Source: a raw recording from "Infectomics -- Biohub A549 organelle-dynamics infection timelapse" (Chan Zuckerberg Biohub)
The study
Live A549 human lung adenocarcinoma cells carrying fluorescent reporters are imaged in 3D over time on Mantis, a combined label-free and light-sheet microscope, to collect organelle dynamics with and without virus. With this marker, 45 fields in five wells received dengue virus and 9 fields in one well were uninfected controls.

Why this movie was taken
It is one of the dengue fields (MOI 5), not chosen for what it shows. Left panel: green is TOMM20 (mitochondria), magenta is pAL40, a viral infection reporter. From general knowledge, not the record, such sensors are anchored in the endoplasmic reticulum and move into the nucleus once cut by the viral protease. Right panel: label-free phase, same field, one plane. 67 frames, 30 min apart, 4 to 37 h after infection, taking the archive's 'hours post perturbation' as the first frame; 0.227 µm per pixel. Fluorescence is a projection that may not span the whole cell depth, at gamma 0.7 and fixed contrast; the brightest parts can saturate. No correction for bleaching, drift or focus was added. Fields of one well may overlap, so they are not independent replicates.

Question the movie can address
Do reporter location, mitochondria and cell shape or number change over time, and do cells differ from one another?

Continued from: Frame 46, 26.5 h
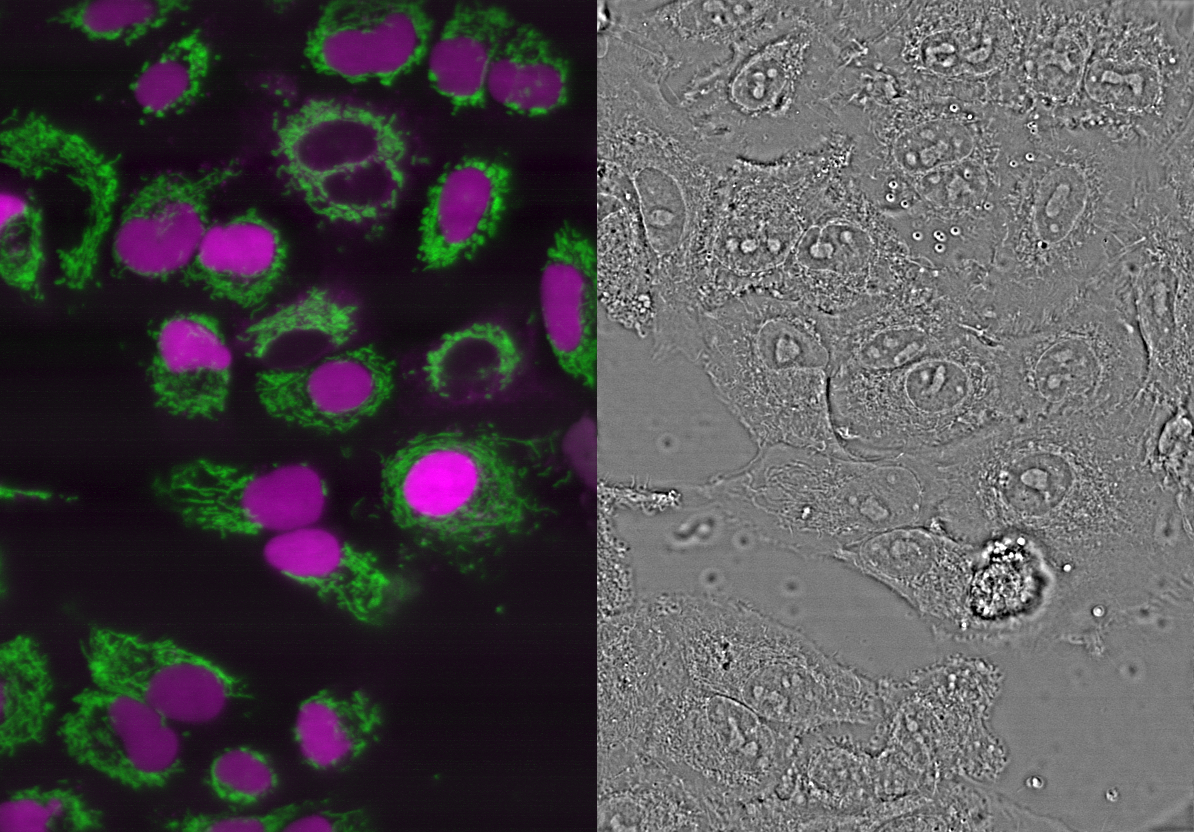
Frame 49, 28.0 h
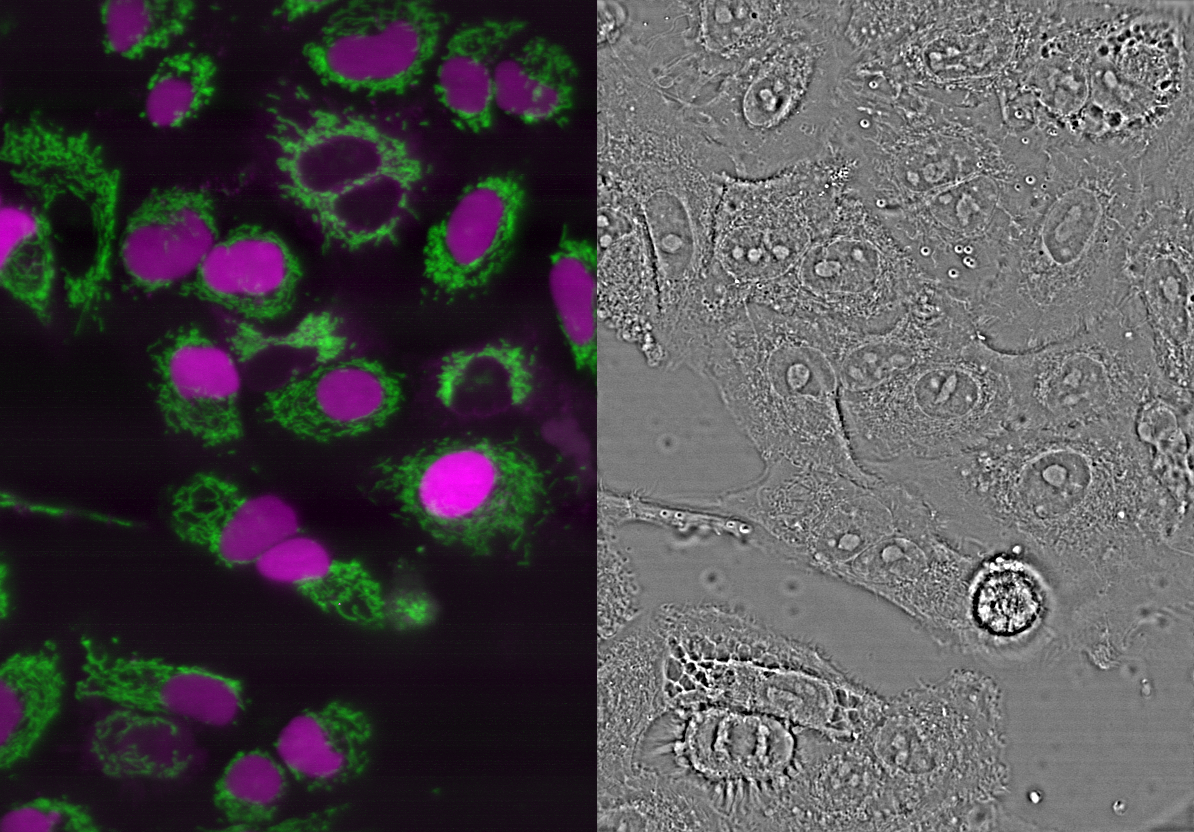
A lower-left cell with nuclear pAL40 divides: between 27.0 and 27.5 h it rounds on retraction fibres and its sensor disperses, and by 28.0 h two parallel bars in phase are probably chromatids separating in anaphase. Infection reported by pAL40 thus still permits chromosome segregation.

Its upper neighbour stays spread with concentrated nuclear sensor but fills with vacuoles, from a small patch at 27.0 h to a mesh around the nucleus by 28.0 h. Many vacuoles also crowd the rim of the upper-right pair. Macropinocytosis, or swollen ER or endosomes in stressed infected cells, could produce this, but no marker identifies the membrane. Mitochondria there stay networked, so death is not yet evident.

The right-edge cell has not divided or regained nuclear sensor, and its pAL40 fades, favouring death. The corpse's TOMM20 haze brightens again, so its earlier disappearance was probably partly loss from the imaged depth. The dark-nucleus sisters stay dark, and the brightest cell keeps its filaments.

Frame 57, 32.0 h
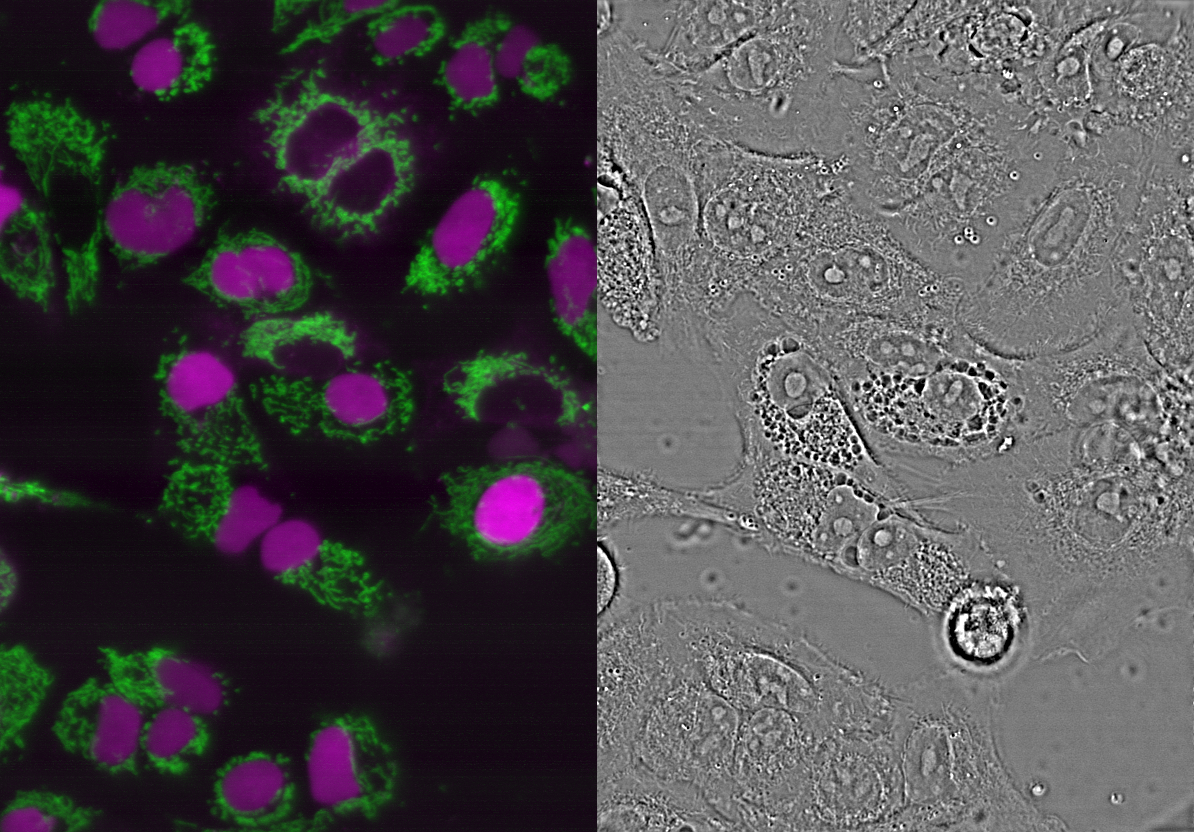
Vacuolation appears in three to four neighbouring sensor-positive cells, starting in the sister beside the corpse by 29.5 h and reaching the left cell, the moderately labelled cell and then the other sister by 31.5–32.0 h. Their nuclei keep concentrated pAL40, but mitochondria in the left and moderately labelled cells shorten into granules as vacuoles appear, without mitotic rounding, suggesting stress-linked fission. Yet the lower-left cell and upper-right pair lose most of their vacuoles, so the state can reverse without immediate death. Osmotic, endolysosomal or ER swelling is possible; Zika virus, a relative, induces vacuoles in other human cells (PMC9555206). The dark-nucleus sisters and the brightest cell show no comparable vacuolation, so cleaved-sensor level alone does not predict it.

The anaphase cell yields two sensor-positive daughters by 28.5 h. The top cell disperses its sensor at 28.5 h, is rounded from 29.0 to 30.0 h, and has split into two blebbing bodies by 30.5 h that flatten by 31.0 h with labelled nuclei, a slower mitosis.

The right-edge cell's dim, even pAL40 now lies between a dark-nucleus sister and the brightest cell. No TOMM20 network returns more than 8 h after it rounded, so death is more likely than delayed mitotic exit, although a body outside the imaged depth would also look dim.

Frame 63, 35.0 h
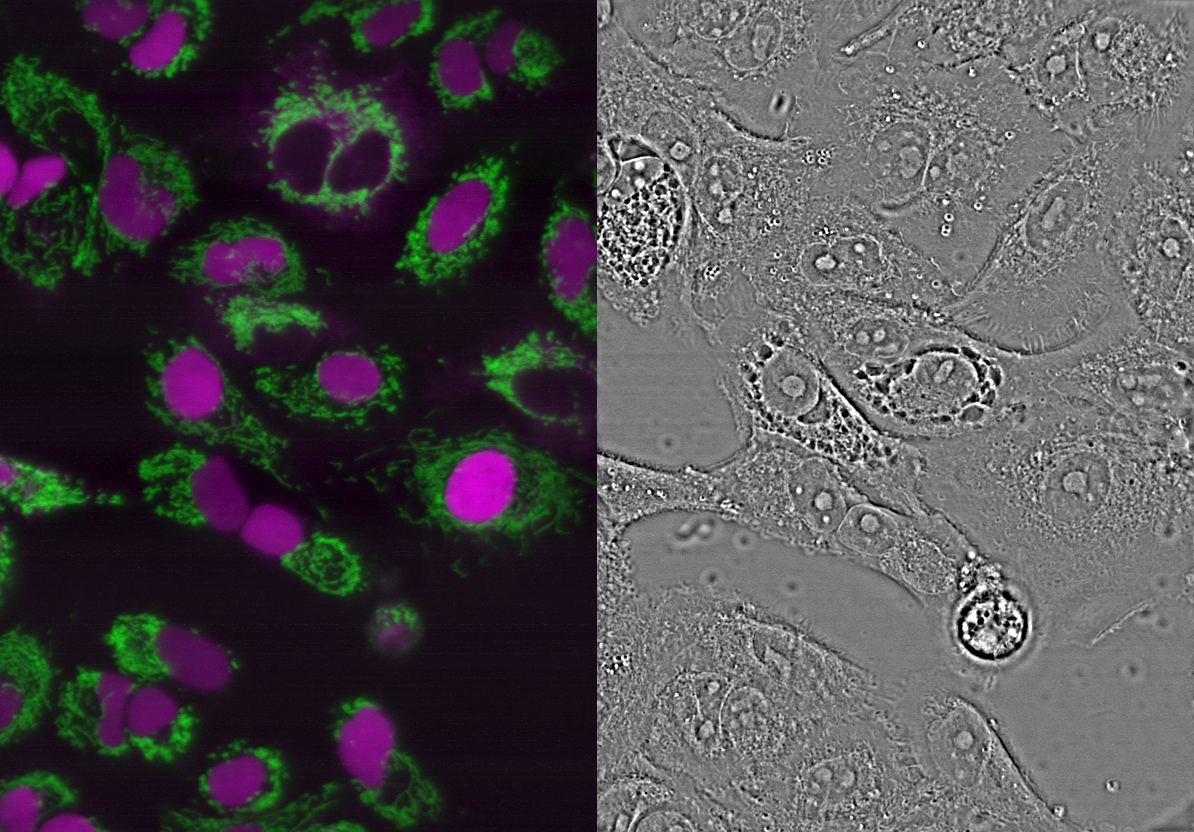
Vacuolation proves largely reversible in these sensor-positive cells. The two sisters beside the corpse lose nearly all their vacuoles by 34.5 h. The left cell thins its mesh, and the moderately labelled cell keeps fewer, partly larger vacuoles around its nucleus, probably through fusion and clearance. Mitochondria in these last two cells lengthen again from granules into short, branching threads, so the fragmentation was probably a stress response rather than early death. Nuclear pAL40 persists throughout, so recovery need not mean the infection has cleared. Meanwhile the upper-left edge cell fills with vacuoles, with sensor-positive nuclei alongside: cells enter this state at different times.

The brightest cell extends filaments farther outward, reversing its earlier drawing-in. The dark-nucleus sisters still do not accumulate sensor, about 13 h after the first such division.

The left-edge neighbour's process thickens, and a sensor-positive nucleus follows it into view, suggesting migration. No new death is evident; the corpse's TOMM20 and pAL40 patches reappear, so its earlier losses were partly imaging depth.

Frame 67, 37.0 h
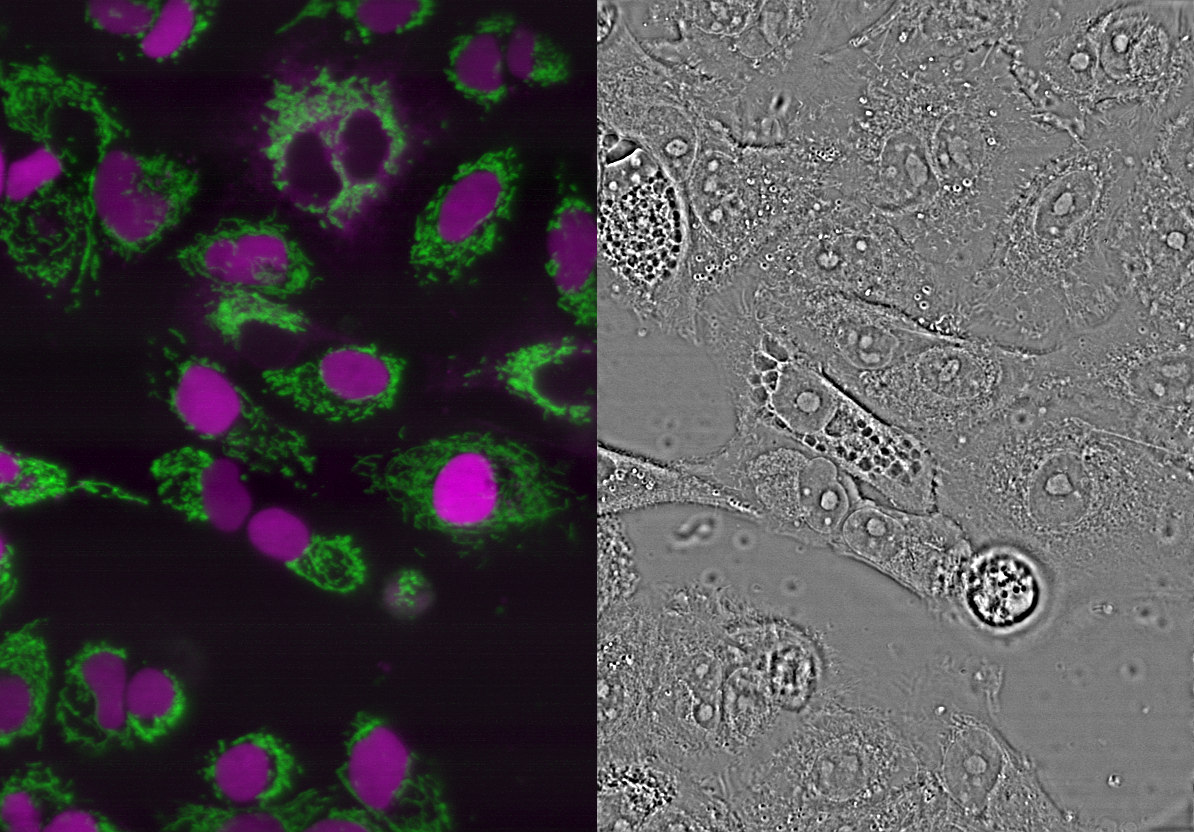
A lower-left cell with nuclear pAL40 collapses, the second clear death among sensor-positive cells. It is the cell that first filled with vacuoles, at 27–28 h, and had cleared them by about 32 h, so clearing vacuoles did not guarantee survival. At 35.5 h it is spread, with a full-sized nucleus and a dense mitochondrial network. By 36.0 h it has contracted into a thick, sharp-edged body, its nuclear sensor shrunken and faded, with sparse TOMM20 elements in a diffuse haze. Almost all signal is gone by 37.0 h, while a crumpled body remains in phase. Loss of both reporters suggests membrane rupture, though lifting out of the imaged depth could contribute. Unlike the binucleate cell, it shows no long blebbing phase, and neither fresh vacuoles nor network collapse gave warning just beforehand.

The moderately labelled cell, by contrast, clears nearly all its vacuoles by 35.5 h and stays spread, but has been followed for under 2 h since. The left cell instead keeps fewer, larger vacuoles, probably through fusion, and a lower-left corner cell appears to begin vacuolating.

The dark-nucleus sisters still exclude sensor, and the brightest cell keeps its filaments at 37 h, so strong protease reporting does not predict early death.

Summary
If pAL40 works like similar sensors, dengue protease made at the ER cuts it and the freed fragment enters the nucleus, so relocation reports viral translation. At 4 h the sensor was cytoplasmic. Nuclear signal was clearest in two cells by 8 h, starting in others, and widespread by 10–12 h. Infection reported this way did not stop the cell cycle: sensor-positive cells divided from about 10.5 h to 30.5 h. Their sensor dispersed, probably at envelope breakdown, and then refilled both daughter nuclei, probably by re-import of already cleaved fragment. Mitochondria shortened for mitosis and then rebuilt perinuclear networks. Two cells with nuclear sensor clearly died: a binucleate cell that blebbed from 16.5 h, probably by apoptosis, and a lower-left cell that collapsed at 36 h. A left-edge cell with hardly any reporter probably died at 25 h, and a right-edge cell that rounded at 23.5 h probably never recovered. From about 27 h, several sensor-positive cells filled with vacuoles. Many cleared them, but the first to do so is the cell that collapsed at 36 h. The brightest cell kept its filaments throughout.

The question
The movie answers this partly. Reporter location clearly changes: most nuclei are dark at 4 h and many are labelled by 12 h. In two uninfected fields nuclei stay darker than their cytoplasm to 37 h, so relocation goes with the virus. Cells differ strongly, since one nucleus brightens far more than its neighbours while two sister pairs still exclude sensor at 37 h. Mitochondria change mainly with division, death (17 and 36 h) or vacuolation (31.5–35 h), with no field-wide collapse. Shape changes follow the same events. About eleven divisions outnumber the deaths, but migration across the field edge prevents a true count. Compact dead-looking bodies also occur in an uninfected field, so single deaths cannot be assigned to dengue, and without a viral antigen stain infection of each cell is inferred.

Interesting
1. Vacuolation reverses but may not be harmless. Vacuoles filled cells and then cleared, while mitochondria in two cells fragmented and re-lengthened (31.5–35.5 h). One cell cleared by about 32 h and died 4 h later. Similar vacuoles appear in fields of two other dengue wells but not in two uninfected fields viewed from 27 to 37 h. Zika virus induces vacuoles described as a mark of paraptosis (PMC9555206); here the source could be ER, endolysosomal or macropinocytic. I am confident of the reversal but not of the source or its link to that death. ER and LAMP1 markers, dextran uptake and counts of later survival would test it.

2. Two dark-nucleus lineages persist. Two neighbouring cells, each with a ring-shaped mitochondrial network, divided at 21.5 and 24 h, yet their daughters never clearly accumulated sensor. Their cytoplasm held as much pAL40 early on as cells that relocated it, so low reporter is unlikely; they may be uninfected or restricting translation. I am confident of the pattern but not the cause. Staining the same cells for NS3 or viral RNA would separate these.

3. Nucleoli may be rounding up. Many look lobed at 12 h, whereas several sensor-positive nuclei at 37 h hold one compact, round nucleolus. Many nuclei in an uninfected field still hold several nucleoli at 37 h. This could mean reduced ribosomal RNA synthesis. My confidence is low, because one phase plane and focus could mislead. Measuring nucleolar shape blind across fields, with fibrillarin staining and 5-ethynyluridine labelling, would test it.

